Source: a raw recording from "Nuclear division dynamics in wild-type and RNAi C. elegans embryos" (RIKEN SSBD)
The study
A collection of 3D time-lapse recordings of early C. elegans embryos, either wild type or with one gene silenced by RNAi, made to measure nuclear division dynamics.

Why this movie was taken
It is one of the wild-type (N2) recordings in the collection, with no gene silenced. It was not selected for what it shows and may be uneventful. Imaging is label-free DIC, so there is no fluorescent marker; grey levels reflect optical relief, not the amount of any molecule. The six panels, in reading order, are six focal planes of the same embryo, 3.5 µm apart, so a nucleus can pass from one panel to the next. Material between or outside these planes may be missed. Scale 0.158 µm per pixel (each panel about 400 pixels wide). There are 180 frames, 40 s apart, from 0 to 119.3 min; zero is the start of recording, and time since fertilisation is not recorded. Anterior is not marked. Each frame was shrunk and divided by its median brightness, so overall brightness changes cannot be interpreted. 26 frames are missing and appear black; these are gaps in this copy, not events.

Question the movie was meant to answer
When and where do nuclei divide in an untreated early embryo, and how do their number, position and timing change over the recording?

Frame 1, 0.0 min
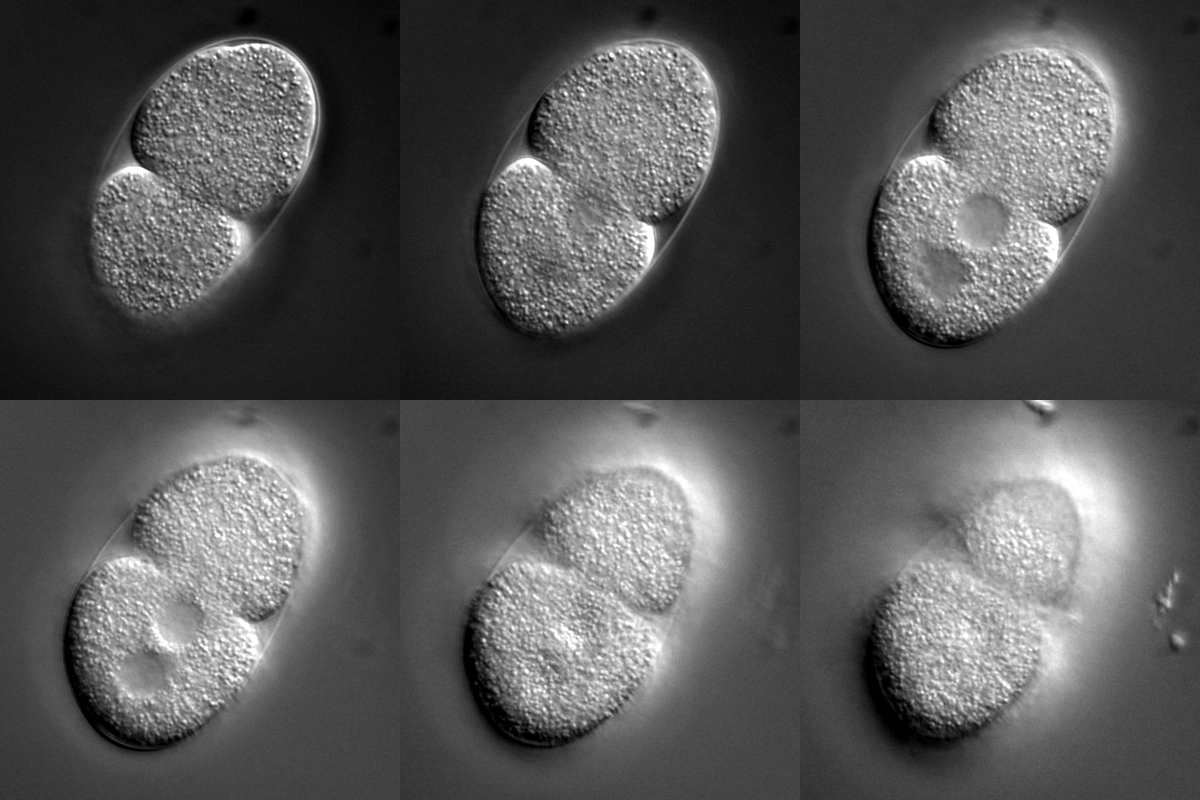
This is a one-cell *C. elegans* embryo inside its eggshell, most likely in late pronuclear migration. Two smooth discs where yolk granules are excluded, clearest in the third and fourth planes, are probably the egg and sperm pronuclei. Both lie in one lobe, one just inside the constriction and the other deeper, and the opposite lobe shows no nucleus. The granular cytoplasm seems continuous between the lobes in the middle planes, so the deep waist is best read as the pseudocleavage furrow, a transient actomyosin constriction, rather than a finished division. A two-cell embryo is less likely, because each cell should then have its own nucleus or spindle.

In other work, the sperm's centrosomes set the posterior pole and nucleate microtubules, along which dynein draws the egg pronucleus toward the sperm pronucleus. On that basis, the lobe holding both is probably posterior, and the disc nearer the waist is probably the egg pronucleus. The pronuclei normally meet, center and rotate, and PAR polarity then pulls the first spindle posteriorly, giving a larger AB and a smaller P1 that divide asynchronously.

With no gene silenced, the recording can show the normal timing and placement of these divisions, a baseline for the RNAi embryos.

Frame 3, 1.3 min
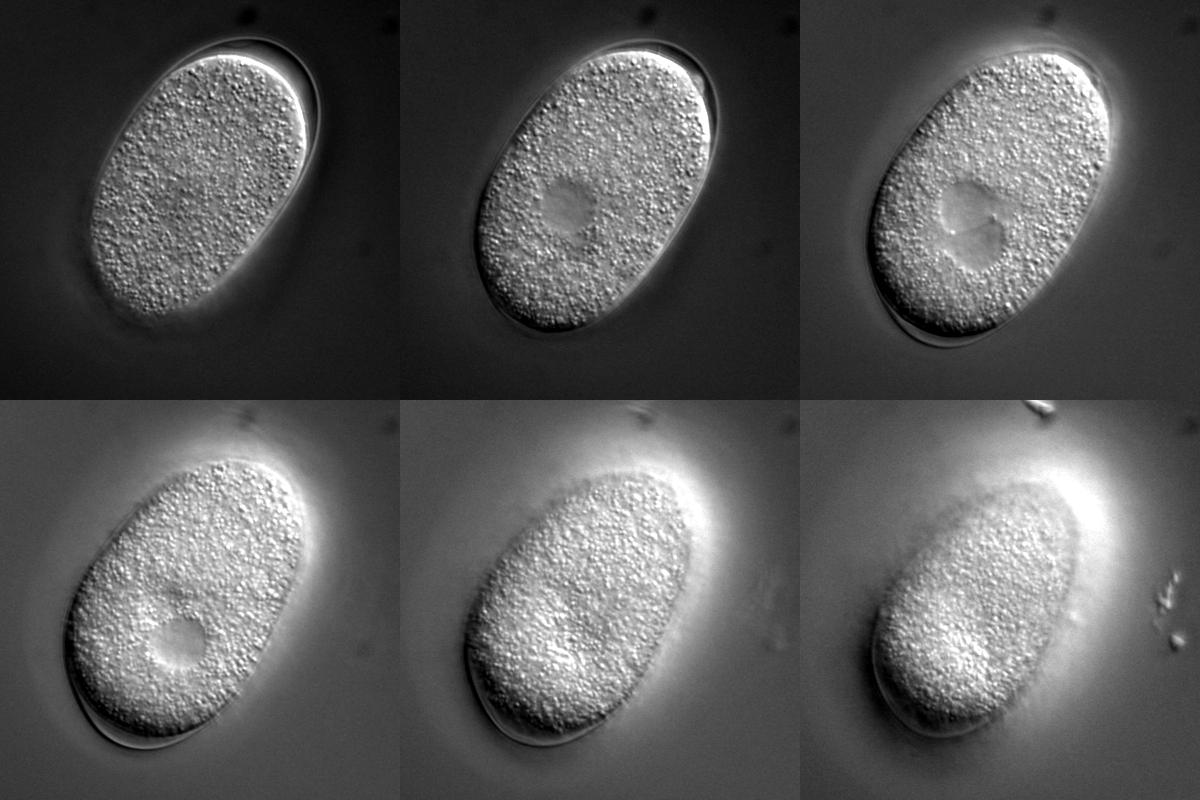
The pronuclei meet and the pseudocleavage furrow relaxes, confirming that this is still one cell. By 0.7 min the furrow has regressed completely and the pronuclei touch in the half read as posterior. Such rapid rounding fits a loss of cortical actomyosin tension, whereas a completed cleavage would leave a membrane between the lobes. The cell now pulls back from the eggshell at both ends.

By 1.3 min the joined pronuclei have moved a few micrometres toward the cell center, and the line through them has swung away from the long axis. They also overlap obliquely in depth, one reaching the second plane and the other the fourth. This is probably the start of centration and rotation. In other work, dynein pulling on astral microtubules drives both, turning the centrosomes beside the pronuclear interface onto the long axis. The interface now lies closer to that axis, though the centrosomes are not resolved. Both pronuclei keep clear outlines, so nuclear envelope breakdown is not yet evident.

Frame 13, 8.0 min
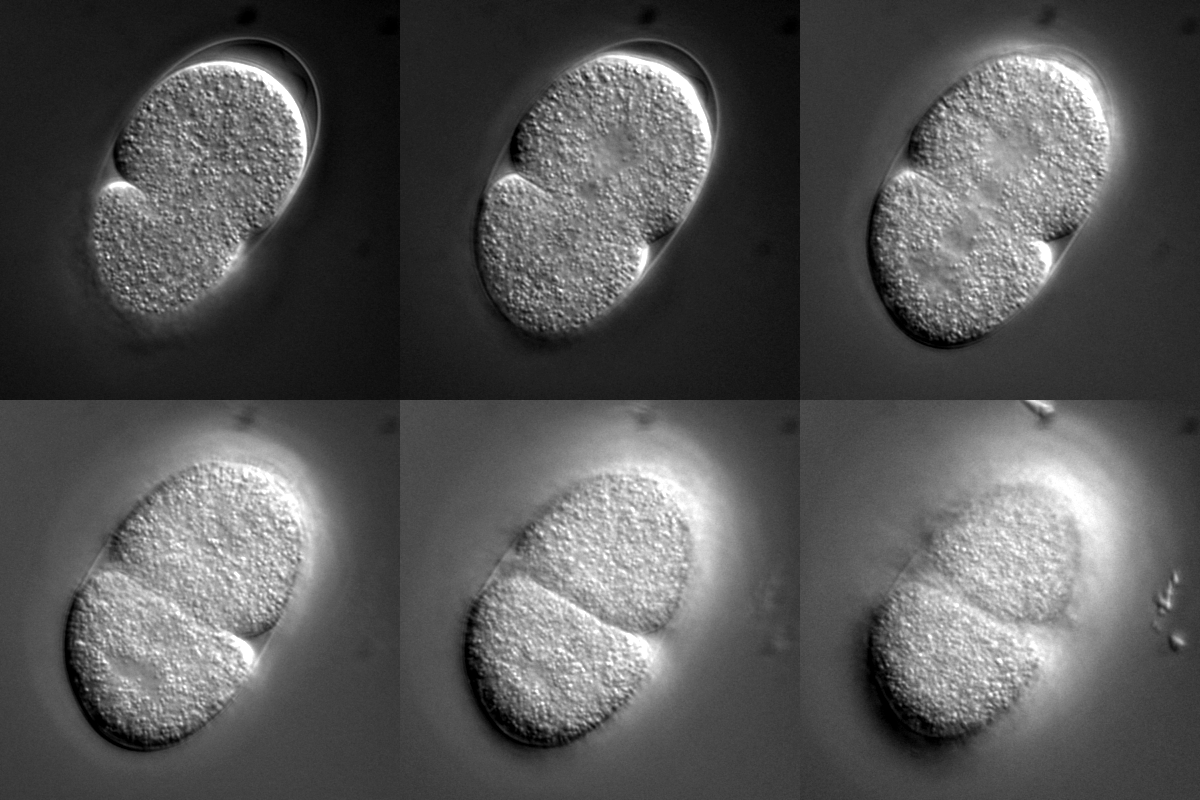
The zygote completes its first mitosis and is cleaving into AB and P1. By 2.7 min the joined pronuclei have centered. Their outline fades between 3.3 and 4.7 min, bracketing nuclear envelope breakdown. By 6.0 min two separated yolk-poor zones lie along the long axis, probably the spindle poles and asters after anaphase onset, so centration did bring the spindle onto that axis.

Shallow indentations at 6.7 min deepen within 1.3 min, consistent with spindle signals activating RhoA and an actomyosin ring. The ring closes off-center: at 8.0 min a boundary spans the three deeper planes, while cytoplasm remains continuous through the first three, where the spindle midzone probably lies. Such eccentric closure is known in normal zygotes. Unlike the pseudocleavage furrow, this one separates two sets of poles.

The half read as anterior is modestly larger, supporting the polarity assignment and a posteriorly displaced spindle. Reformed nuclei are not yet distinct.

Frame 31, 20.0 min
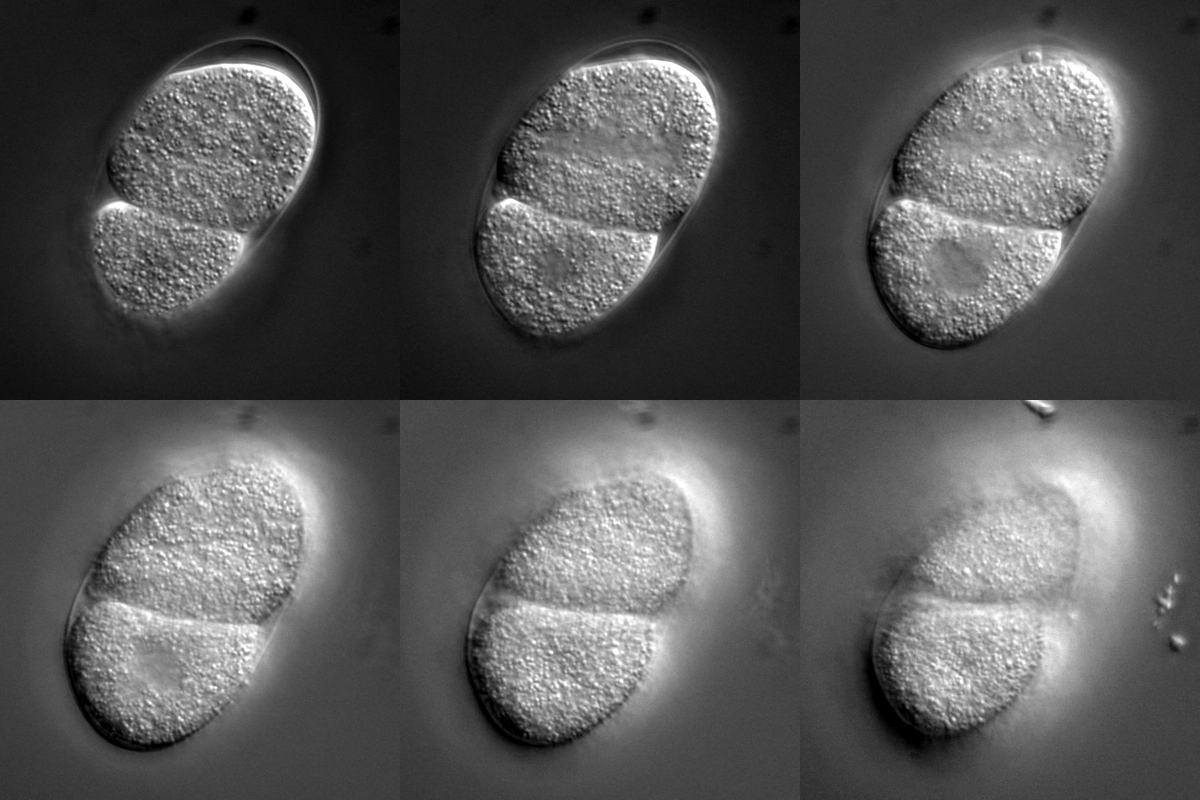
AB enters its second mitosis ahead of P1, the asynchrony expected of a wild-type two-cell embryo. Cytokinesis appears finished by 10.0 min, when a boundary spans the planes and a small reformed nucleus sits in each daughter, AB's close to the new membrane. Through 16.0 min both nuclei enlarge, probably by nuclear import during a short, mostly S-phase interphase, and AB's moves to its cell center.

AB's nuclear outline softens at 18.0 min and is blurred and drawn out by 18.7 min. By 19.3 min a long yolk-poor band, probably the spindle with its asters, spans most of AB parallel to the AB–P1 boundary. This puts AB's nuclear envelope breakdown near 18–19 min, and a band that long suggests anaphase is beginning by 20.0 min, although chromosomes are not resolved. P1 still has a nucleus, shifted slightly toward AB, though its edge is less crisp at 20.0 min. Other work attributes P1's delay to its smaller size, checkpoint activity and less PLK-1.

Between 19.3 and 20.0 min AB's spindle band and the AB–P1 boundary swing the same way. The boundary, until then within a few degrees of transverse to the embryo's long axis, becomes about 15° oblique, probably as the elongating spindle skews inside the eggshell.

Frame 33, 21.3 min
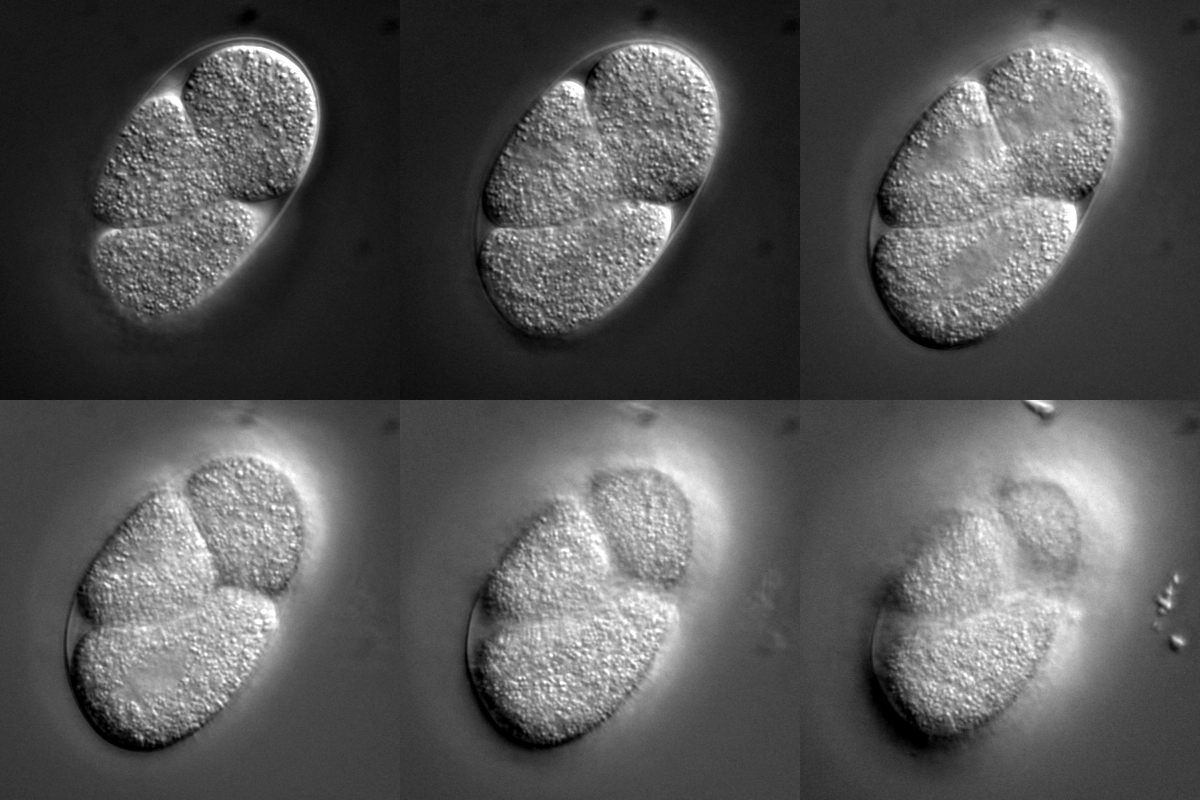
AB is cleaving into two daughters while P1 still lags, so the wild-type asynchrony holds. The furrow cuts across the middle of AB's former spindle band, and in the third plane a yolk-poor zone now lies on each side, as expected once anaphase has separated the poles. The ring closes mainly from the side opposite P1: in that plane its tip stops partway and granular cytoplasm still seems continuous near P1, whereas other planes show a boundary nearly reaching P1.

The AB daughters also slide out of register. One keeps broad contact with P1 (probably ABp), the other sits farther anterior (probably ABa), and the P1 boundary swings on to about 45° from transverse, continuing the rotation that began with AB's spindle. In other work, the elongating AB spindle skews inside the confining eggshell, helping set the dorsal–ventral axis.

P1's nuclear outline is lost, and its clear zone is elongated and blurred roughly along the embryo's long axis. P1 has therefore probably broken down its nuclear envelope since 20.0 min and is building its own spindle.

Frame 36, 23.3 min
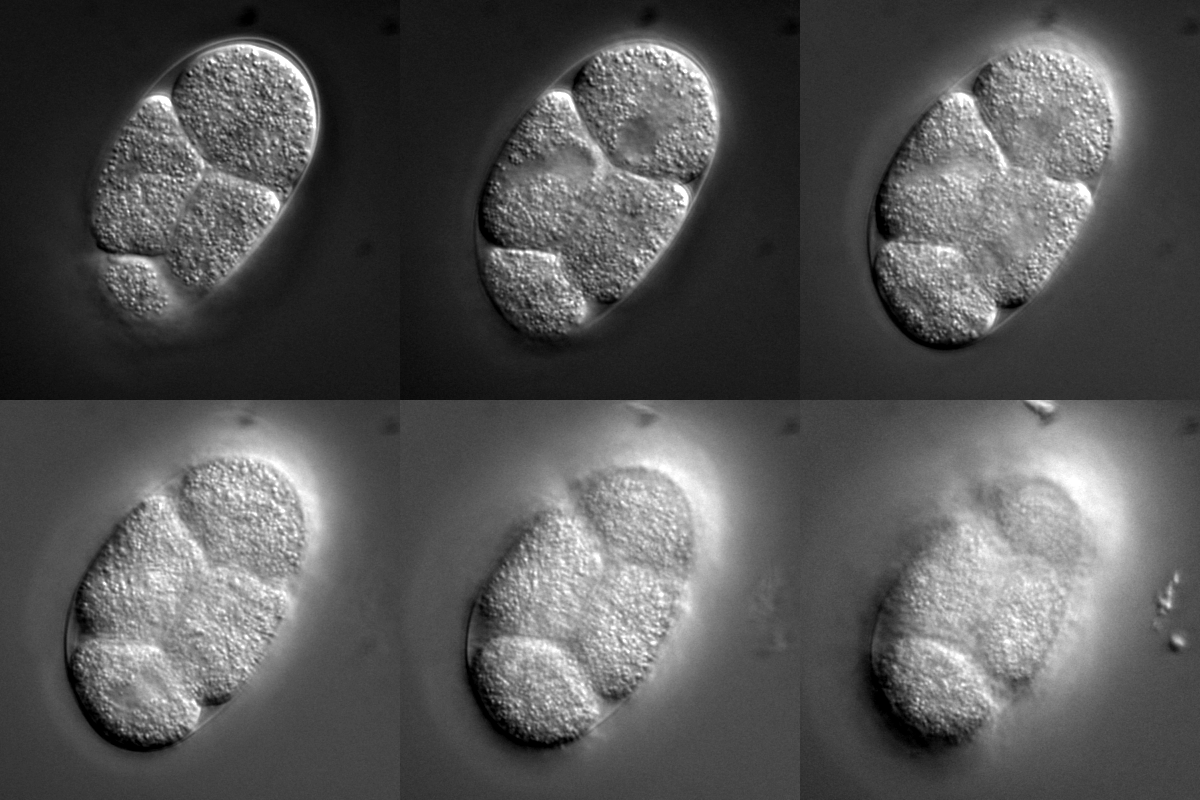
P1 cleaves about 2 min after AB, giving a four-cell embryo: ABa, ABp, EMS and P2. P1's clear zone lengthens obliquely toward ABa through 22.7 min. By 23.3 min a cleft separates P2 from EMS across the planes, though final abscission cannot be judged. P2's yolk-poor zone lies in the fourth plane and EMS's streak in the third, so the spindle probably tilted in depth. P2 looks smaller than EMS in the upper planes, as expected of an unequal division.

Meanwhile ABa and ABp exit mitosis: small nuclei reform by 22.7 min on either side of their shared boundary, then enlarge slightly.

ABp now touches P2 and ABa does not, supporting the earlier naming. In other work, this contact lets P2's APX-1 activate GLP-1/Notch in ABp only, while P2 also polarizes EMS through Wnt. Such signaling is invisible here.

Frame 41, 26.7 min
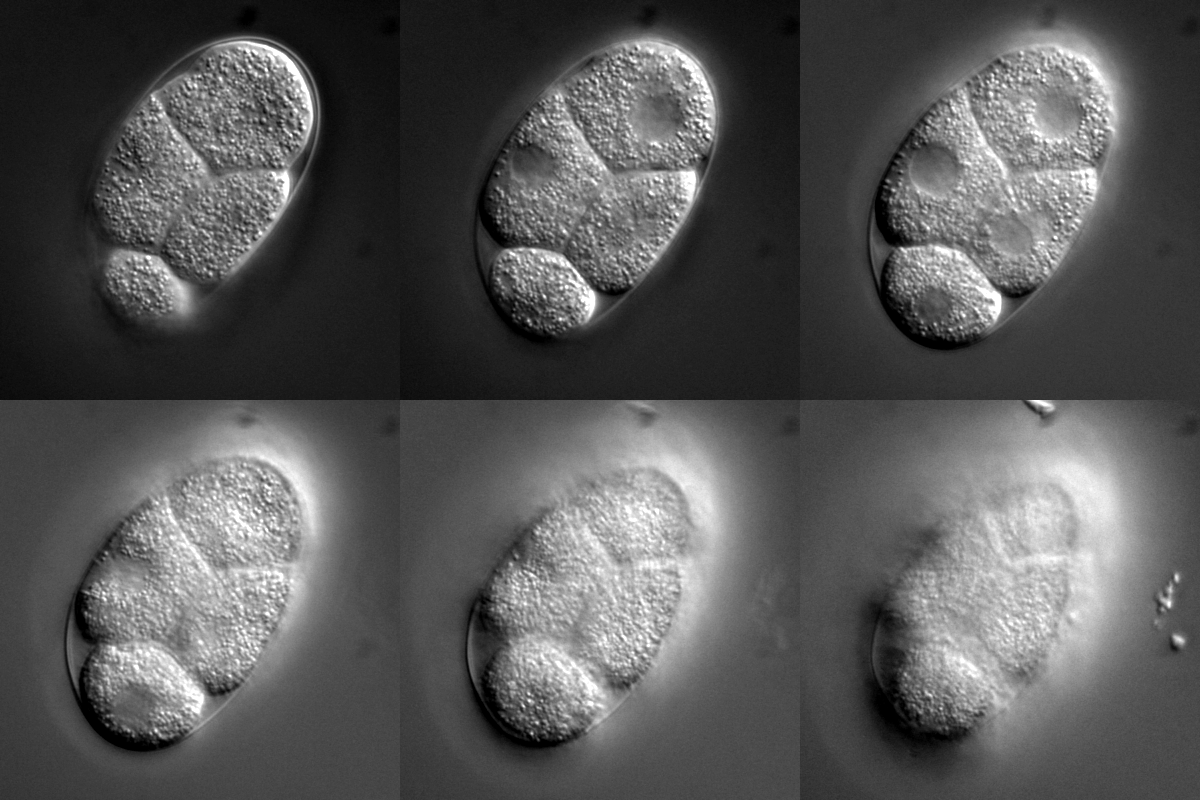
All four cells are now in interphase, and the nuclei repeat the order in which the divisions occurred. ABa and ABp rebuild theirs first: both grow into large, sharp-edged discs by 26.0–26.7 min, probably as import swells them during S phase. They also leave their shared boundary, ABp's moving toward the outer side of its cell, probably through microtubule–dynein centering. EMS's nucleus becomes distinct in the third plane from about 25.3 min and enlarges. P2's lies deeper: by 26.0–26.7 min it forms a disc about 6 µm wide in the fourth plane, and only part of it reaches the third. P2's nucleus therefore recovers close behind its sister's, and a nucleus in each cell confirms that P1's division yielded two nucleated daughters.

ABa, ABp and EMS relax from mitotic rounding. The notches between ABa and its neighbours largely fill in, and those contacts straighten, consistent with falling cortical tension and cadherin-based adhesion known from other work. P2 instead stays compact and rounded, with a persistent gap beside ABp at the eggshell, but keeps its contacts with ABp and EMS, so the signaling geometry is preserved.

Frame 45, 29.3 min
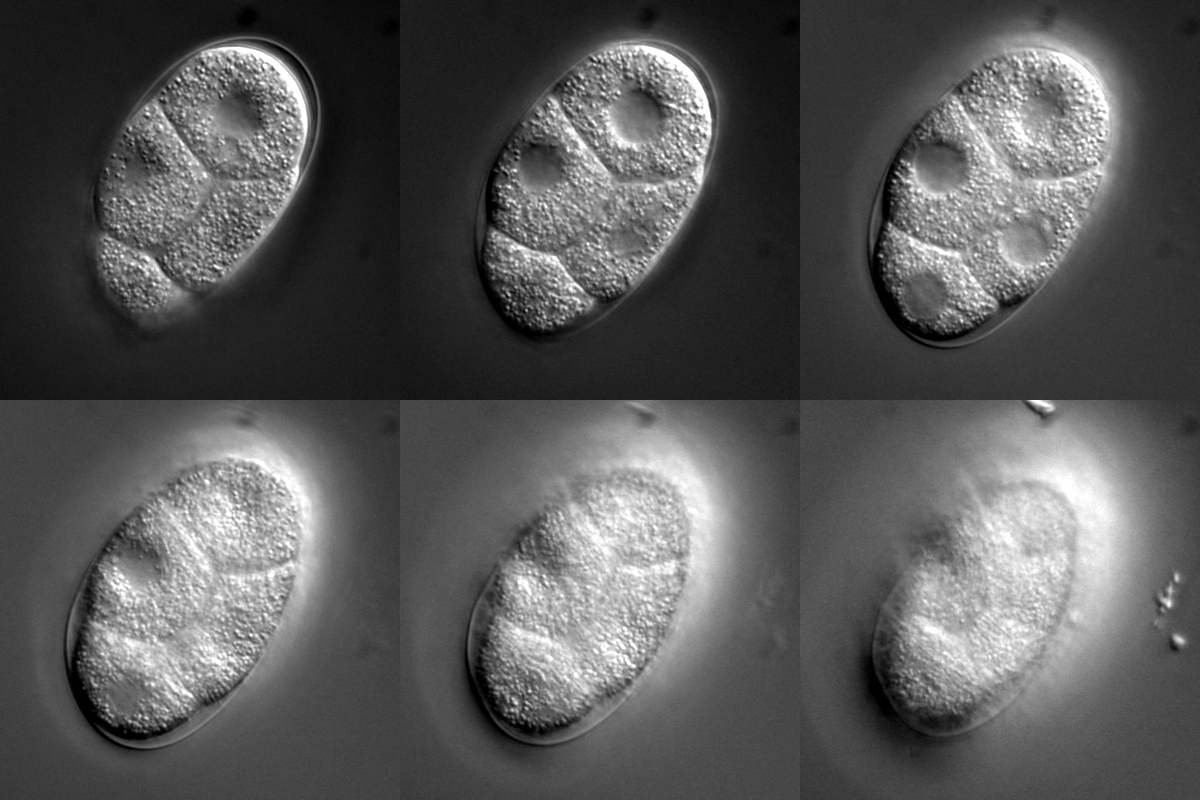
P2 now leaves its rounded post-mitotic state and spreads against its neighbours, so its earlier compactness was mostly a delay, matching its later division. Between 26.7 and 29.3 min its dome-like border with ABp and EMS flattens, the cell becomes wedge-shaped, and the notch beside ABp narrows, with most of the change from 28.0 min onward. Falling cortical tension, combined with cadherin adhesion, probably lets the contacts widen. A broader ABp–P2 contact would also favor the Notch signaling known from other work, though no signaling is visible here.

P2's nucleus keeps a width of about 6 µm but becomes clearer in the third plane, lying toward the outer side of the cell. This is better explained by a shift in depth than by growth: ABa's nucleus also appears in the first plane and EMS's in the second over the same minutes, so a slight embryo roll or focus drift could move all three without movement inside the cells. All four nuclei are now distinct in the third plane, and ABa and ABp keep sharp outlines, so no cell shows nuclear envelope breakdown.

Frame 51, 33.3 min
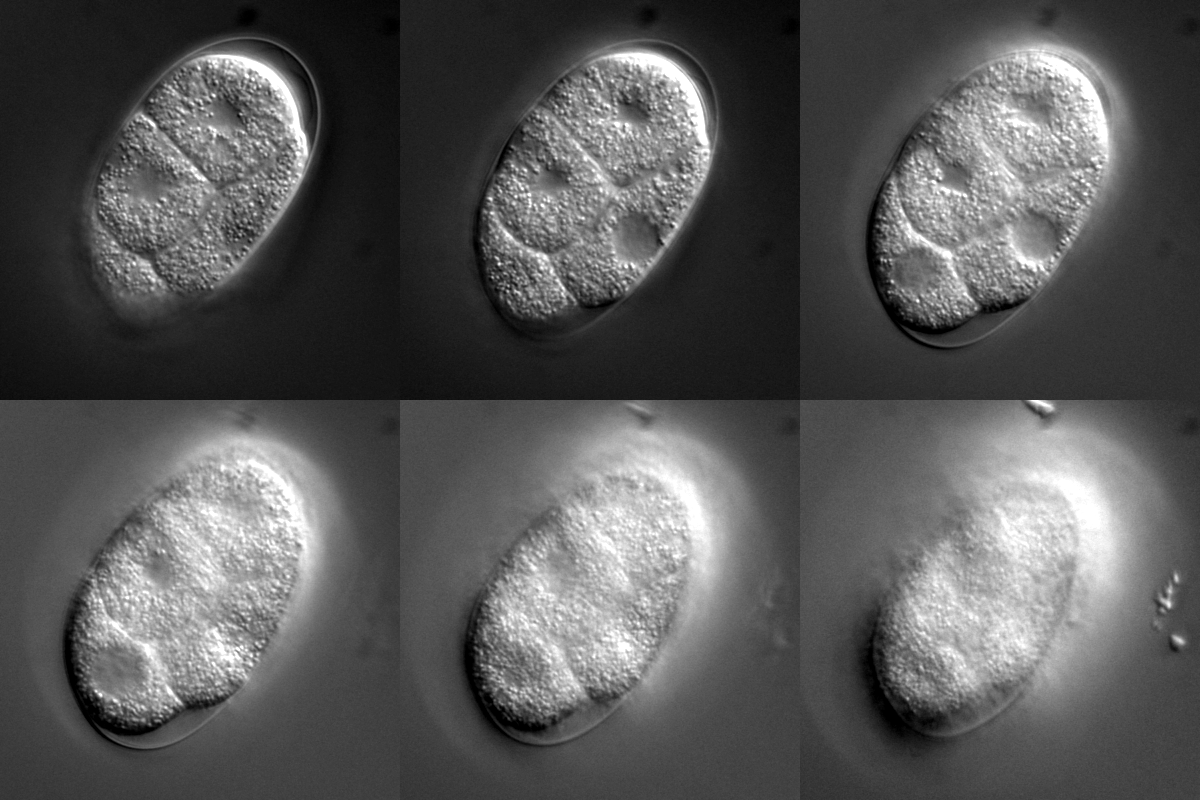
ABa and ABp enter their next mitosis together, while their later-born neighbours EMS and P2 remain in interphase. Both AB daughters keep large round nuclei through 31.3 min, ABp's moving back from the outer side toward the cell center. By 33.3 min these discs have collapsed into small, irregular yolk-poor zones, placing nuclear envelope breakdown between those times. ABp's zone recurs through the first four planes, so its spindle may run largely in depth, as expected if this view is along the left–right axis; blur and unresolved poles leave this uncertain.

ABp also rounds up: from 30.7 min its border with EMS and P2 bows outward, probably as cortical tension rises, and P2 now fits partly around its side.

EMS and P2 keep distinct nuclei. P2's becomes larger and clearer in the fourth plane, while EMS's sits near the outer surface. The AB lineage therefore keeps its lead, which in other work reflects unequal inheritance of cell-cycle regulators as well as size.

